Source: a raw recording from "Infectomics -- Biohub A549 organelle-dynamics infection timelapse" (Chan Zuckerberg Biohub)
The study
Live A549 human lung adenocarcinoma cells carrying fluorescent reporters are imaged in 3D over time on Mantis, a combined label-free and light-sheet microscope. With this marker, 30 fields in five wells received Zika virus at MOI 5 and 6 fields in one well were uninfected controls. Fields of one well can overlap, so they are not independent replicates.

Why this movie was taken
It is one of many fields in a collection on organelle dynamics during infection, not chosen for what it shows; it may be uneventful. Left: fluorescence, green = G3BP1 (cytosolic; gathers in stress granules), magenta = pAL17, a viral infection reporter. From general knowledge, not the record, flavivirus sensors of this kind are anchored in the endoplasmic reticulum and move to the nucleus once cut by the viral protease. Right: label-free phase of the same field, one plane. 55 frames, 30 min apart, 3 to 30 h after infection (taking the archive's 'hours post perturbation' as the first frame); 0.227 µm per pixel. Fluorescence is a projection that may not span the cells' whole depth, at gamma 0.7 with fixed contrast; bright parts can saturate. Bleaching, drift and focus are uncorrected.

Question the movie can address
How, if at all, do the distributions of G3BP1 and the infection reporter, and the cells' shape and number, change over time after Zika virus is added?

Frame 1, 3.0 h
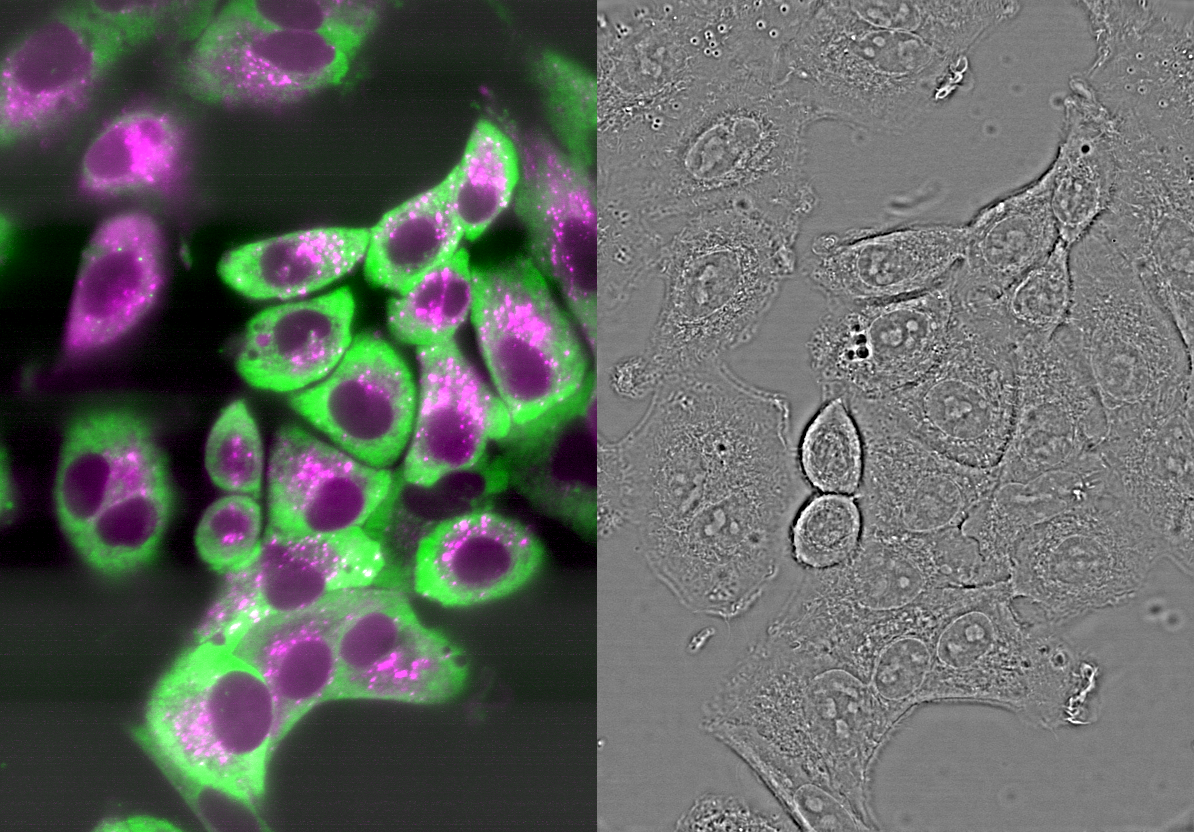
These A549 lung epithelial cells are in the early hours of a Zika challenge, and neither reporter yet shows a clear response. G3BP1 is an RNA-binding protein that normally stays dispersed in the cytosol. When stress stalls translation, for instance after PKR senses viral double-stranded RNA, it condenses with untranslated mRNA into stress granules; in other studies, flaviviruses often blunt this response. Zika replicates on endoplasmic reticulum membranes, where its NS2B-3 protease could cut pAL17 and release it to the nucleus, if the sensor works as its class usually does.

At 3 h, G3BP1 fills the cytoplasm smoothly and is excluded from the nuclei in most cells. One elongated, G3BP1-poor cell holds a few tiny puncta, too few to call a stress response. pAL17 sits mainly in perinuclear clusters and spots, with nuclei dim, as expected before much viral protease accumulates; the spots may be reporter in secretory or degradative compartments. Expression of both proteins varies widely between cells, so each cell must be its own baseline.

The cells look healthy: most are spread, with distinct nuclei and nucleoli, in a loose colony. Two small, rounded neighbours are probably recent daughters, and one large cell has two nuclei, a baseline feature rather than evidence of infection.

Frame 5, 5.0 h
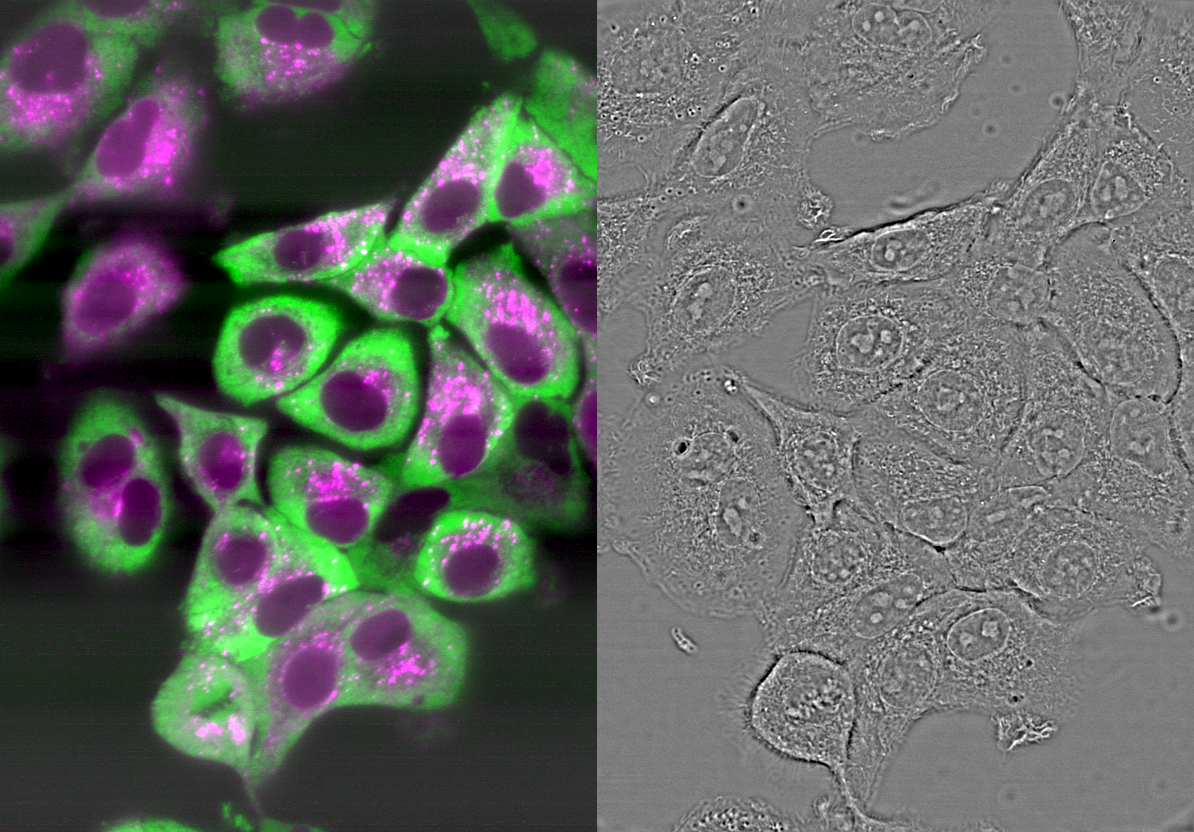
The colony is still growing and moving rather than showing a stress or infection response. The large, G3BP1-bright cell at its lower edge enters mitosis: its nucleus is intact at 4.5 h, but by 5.0 h the cell has rounded, its nuclear outline is gone, and condensed chromosomes lie in the middle. G3BP1 surrounds an irregular excluded area, while pAL17 gathers in clumps beside the chromosomes, probably membrane compartments displaced by the spindle. With no nuclear envelope, this cell's pAL17 position cannot report protease activity.

The two small, rounded neighbours flatten and spread, and one extends a pointed process, supporting the reading that they are daughters readhering after division. An elongated edge cell puts out small, G3BP1-filled bumps at 3.5 h and has mostly smoothed by 4.5 h, suggesting transient blebbing or edge remodelling.

Elsewhere G3BP1 stays diffuse and pAL17 stays in perinuclear spots with dim nuclei, so there is no visible sign of sensor cleavage or stress granules. This does not exclude early infection, since viral protease may still be scarce.

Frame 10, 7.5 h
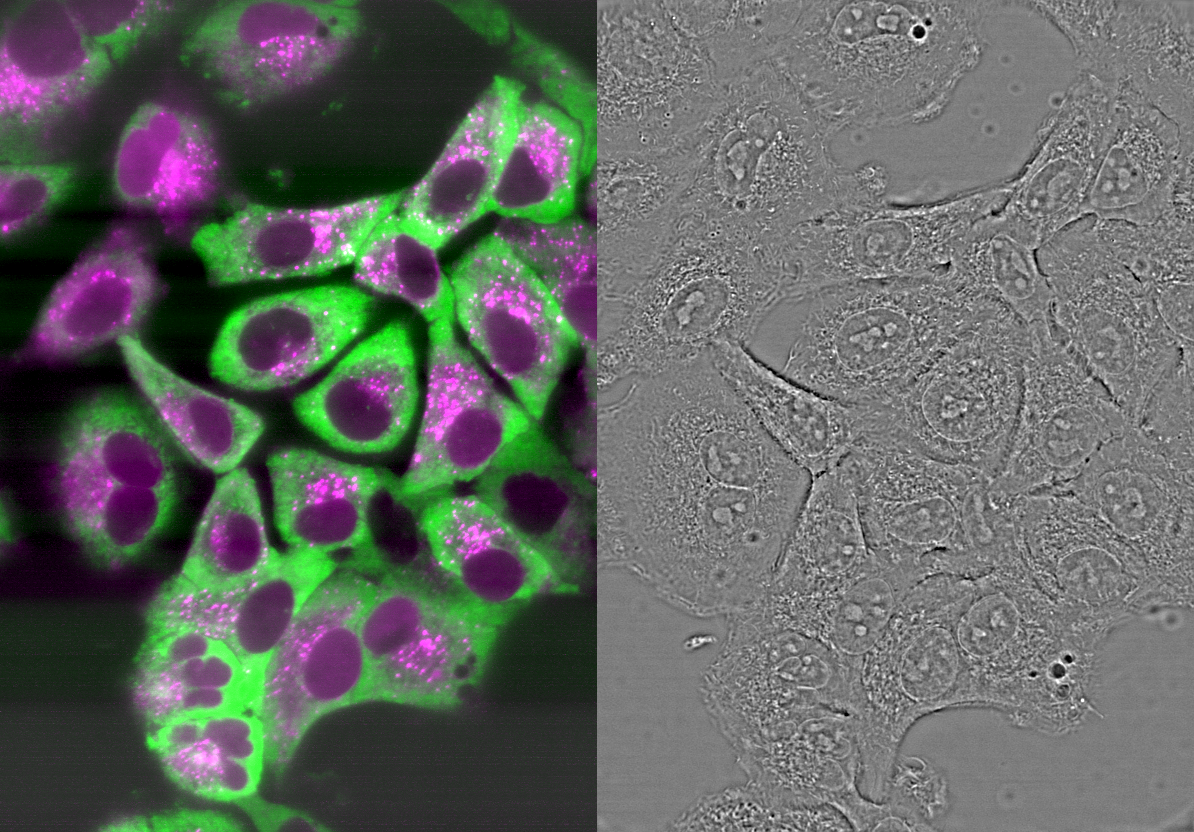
The mitotic cell completes its division, but its daughters rebuild abnormal nuclei. Two rounded daughters are separate by 5.5 h. From 6.0 h they flatten, with small G3BP1-filled blebs at their edges, and each forms several nuclear lobes or separate micronuclei instead of one oval nucleus. These lobes exclude G3BP1, persist to 7.5 h, and crowd around a perinuclear pAL17 cluster, probably membranes gathered near the centrosome. Uneven chromosome segregation, or envelopes closing around scattered chromosomes, would explain this. Zika disturbs mitosis in other cell types (PMC5180086), but lobed nuclei are also common in uninfected wells of this same line, so the virus is not needed to explain them.

One of the earlier presumed daughters elongates its pointed process toward a neighbour, showing continued motility. Elsewhere G3BP1 stays diffuse, so there is no stress-granule response. pAL17 gives its first hint of change: in the pAL17-rich, G3BP1-poor cell near the colony's upper edge the nucleus brightens by about a quarter between 5.0 and 7.5 h, overtaking the surrounding cytoplasm, while most other nuclei stay level or dim. One cell is too few to call sensor cleavage yet.

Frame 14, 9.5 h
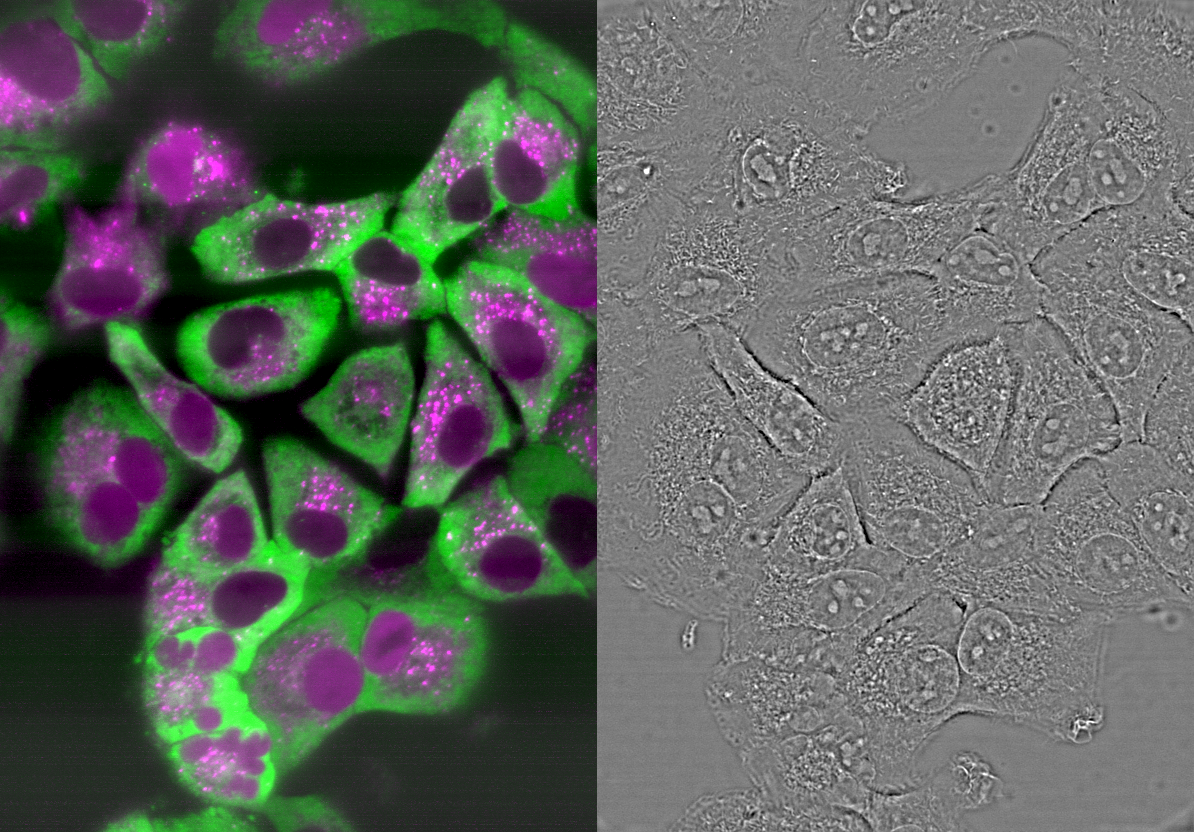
The infection sensor has probably begun to be cut in a few cells. In the pAL17-rich, G3BP1-poor cell near the upper edge, nuclear pAL17 is now about one and a half times its 5.0 h level and clearly outshines the cytoplasm. Both nuclei of the binucleate cell, a cell at the top edge and the two lower cells have also brightened since about 7-8 h, while several neighbours' nuclei dim, so a field-wide brightness change cannot explain it. This timing fits a dengue-tested sensor of this class, which enters nuclei from about 8 h after infection (PMC9640912).

The triangular cell at the colony's centre meanwhile most likely enters mitosis. Its nucleus is large, round and G3BP1-free through 9.0 h. By 9.5 h the cell has drawn in its edges, its nuclear outline is gone in phase, and G3BP1 occupies the former nuclear area around small gaps, probably condensed chromosomes after envelope breakdown. A spindle or division would settle this.

The two abnormal daughters keep their fragmented nuclei, with lobes shifting position. G3BP1 stays diffuse; the sparse specks in the pAL17-rich cell lie over its bright pAL17 cluster and are no evidence of stress granules.

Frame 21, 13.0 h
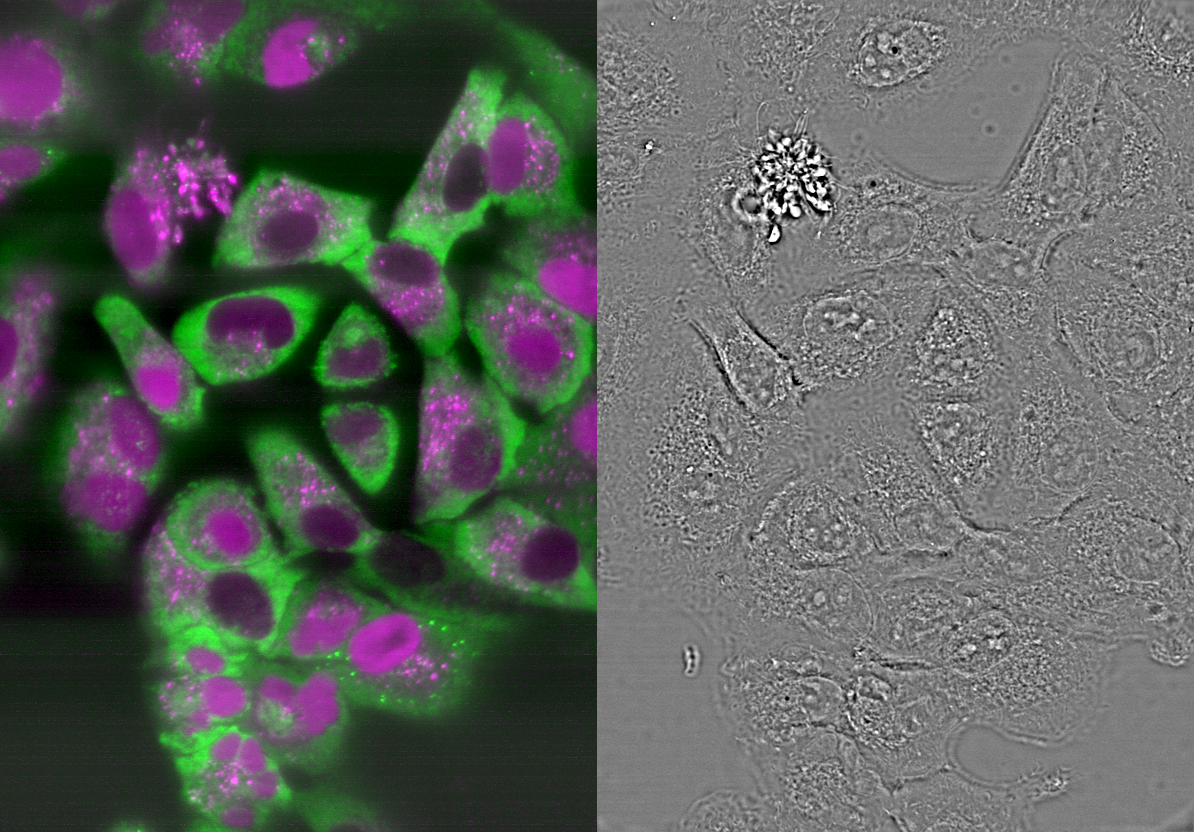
Sensor cleavage now spreads through much of the colony, and the first stress-granule-like puncta follow. From about 10 h nuclear pAL17 rises steeply in the thin elongated cell, more than doubling by 13.0 h, and from about 11-12 h in the rounded cell below the centre and several others, while some cytoplasmic spots fade. Close neighbours keep dark nuclei, so unequal viral protease levels explain this better than focus or brightness.

Discrete G3BP1 puncta appear first at 12.5 h, in a cell at the left edge whose pAL17 nucleus has brightened and in one at the upper right corner; by 13.0 h the lower cell with a bright pAL17 nucleus holds many. Cleavage thus becomes visible hours before condensation in the cells where both can be followed. Most cells keep G3BP1 diffuse.

The triangular cell was indeed in mitosis: it yields two round daughters by 10.0 h, which rebuild nuclei by 10.5 h and spread. A lower cell rounds at 10.0 h and divides by 10.5 h, but its daughters develop lobed nuclei.

The pAL17-rich, G3BP1-poor cell near the upper edge, the first whose nucleus brightened, collapses into a blebbed cluster between 11.5 and 12.0 h without stress-granule-like puncta. This resembles apoptosis and is plausibly an early death from infection.

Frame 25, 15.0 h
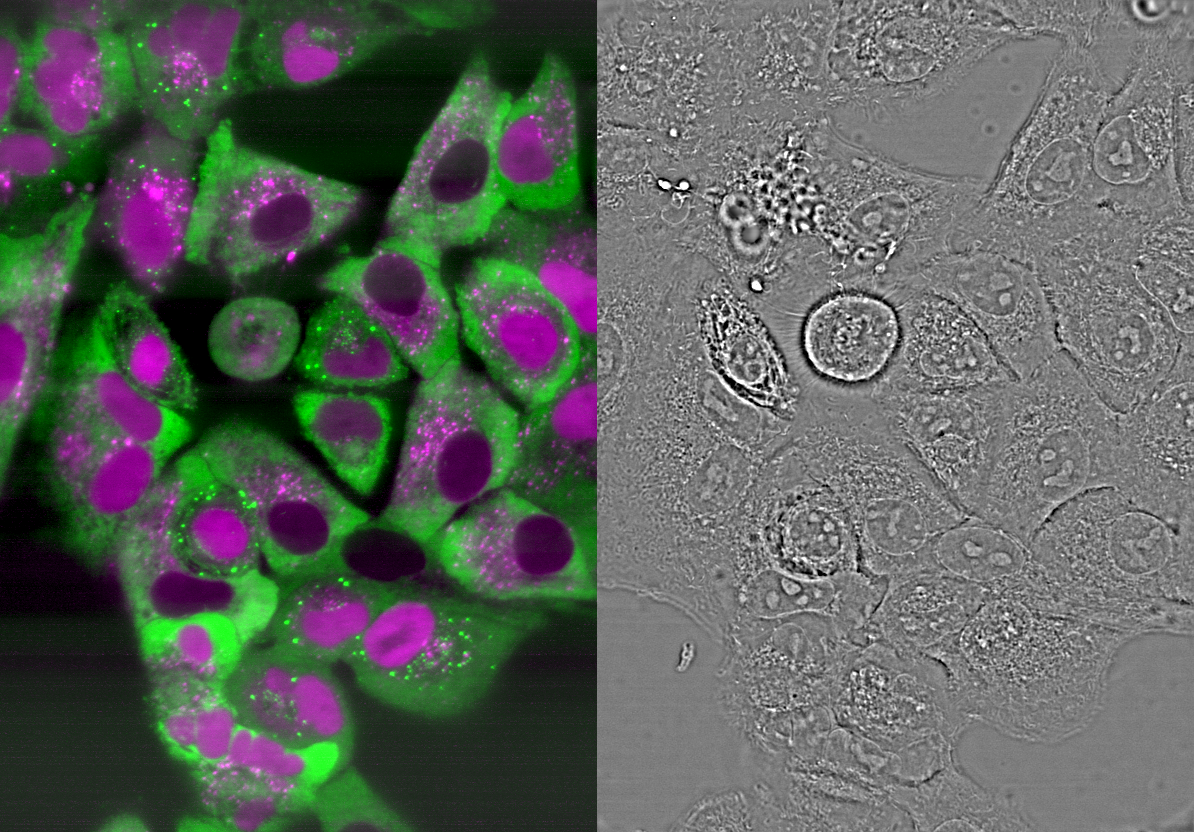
A stress-granule-like response is now spreading through a subset of the cells. G3BP1 puncta persist in the lower cell and appear in its neighbour, in the pAL17-rich cell near the dead remnants (from 14.0 h), and by 15.0 h in the rounded cell below the centre and one small triangular daughter. Most have moderate to bright pAL17 nuclei, while cells with dark nuclei keep G3BP1 diffuse. This fits condensation after infection stalls translation, probably through PKR. The match is imperfect: the triangular cell's sister, with a similar nucleus, lacks comparable puncta.

The thin elongated cell, with one of the brightest pAL17 nuclei, develops G3BP1-free holes at 14.0 h and a strongly vacuolated cytoplasm by 14.5 h; the rounded cell follows with a perinuclear ring of similar texture. Zika causes endoplasmic reticulum-derived vacuoles in other cells, so this is probably cytopathic, though vacuole identity is untested.

The lens-shaped central cell, with a dim pAL17 nucleus, loses its nuclear boundary from 14.5 h and is spherical by 15.0 h, most likely entering mitosis.

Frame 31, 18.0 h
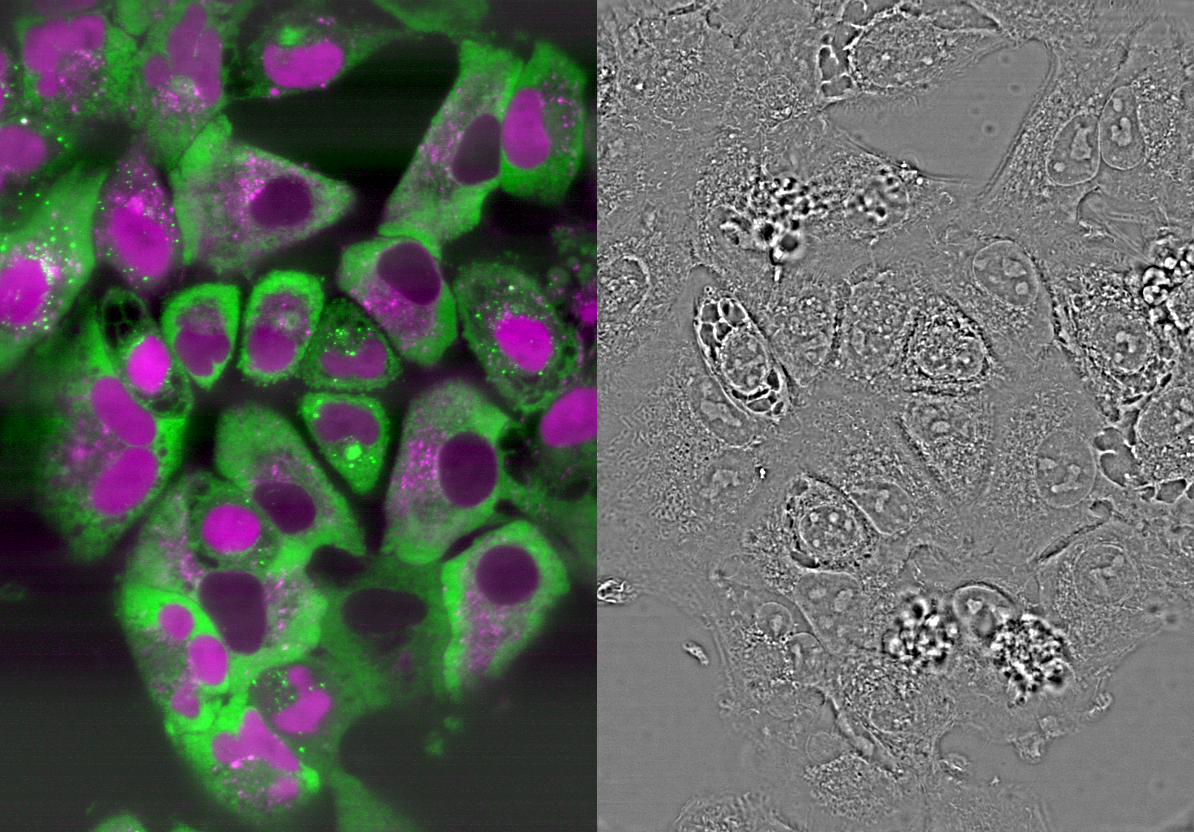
Infected-looking cells are now dying, while cells with dark pAL17 nuclei keep diffuse G3BP1 and stay intact. The two lower cells with bright pAL17 nuclei and G3BP1 puncta are spread at 16.5 h; one becomes a blebbed cluster by 17.0 h and the other by 17.5 h. This abrupt collapse resembles apoptosis, and a further cell at the colony's right edge follows by 18.0 h. In the lower pair, death comes after both sensor gain and G3BP1 condensation, so infection is a strong candidate cause, as it was for the first death near the upper edge.

The triangular cell's other daughter, the exception noted at 15.0 h, gains puncta by 15.5 h, strengthening the link with the sensor; one becomes a large juxtanuclear body, perhaps by fusion. The rounded cell's puncta instead largely fade, so the condensates can dissolve, whether through stress recovery or viral interference. A right-hand cell with a bright nucleus develops peripheral vacuoles from 16.0 h and then more puncta, and the thin cell's vacuoles enlarge.

The spherical central cell divided by 15.5 h; its daughters have indented nuclei.

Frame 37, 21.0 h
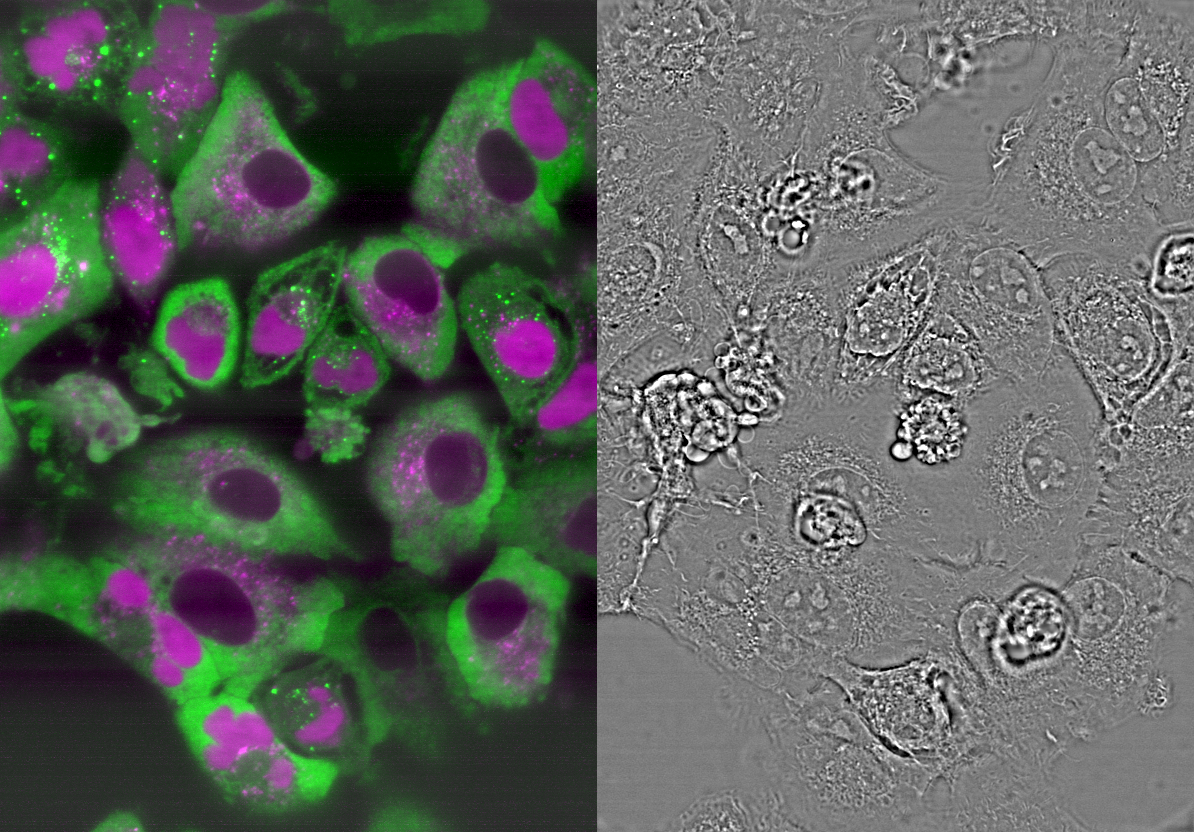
The infected-looking cells are now dying in quick succession, while the cells with dark pAL17 nuclei stay spread with diffuse G3BP1. The large binucleate cell, the rounded cell and a bright-nucleus cell at the upper gap all collapse into blebbed clusters by 19.5 h. The small triangular daughter follows by 20.5 h, after its compact juxtanuclear G3BP1 body loosens into a diffuse patch, and the vacuolated thin cell by 21.0 h. The thin cell survived over six hours of vacuolation, whereas the binucleate cell showed only small vacuoles and no prominent puncta. Stress granules are therefore not an obligatory visible step before death, which looks apoptotic but could be another lytic form.

One of the spherical cell's daughters elongates and vacuolates by 19.0 h, then gains G3BP1 puncta by 20.0 h as its nuclear pAL17 becomes more distinct; its sister keeps diffuse G3BP1. Puncta also increase in the upper-left cells and a lobed-nucleus daughter below. Dark-nucleus cells may be uninfected or simply later in infection.

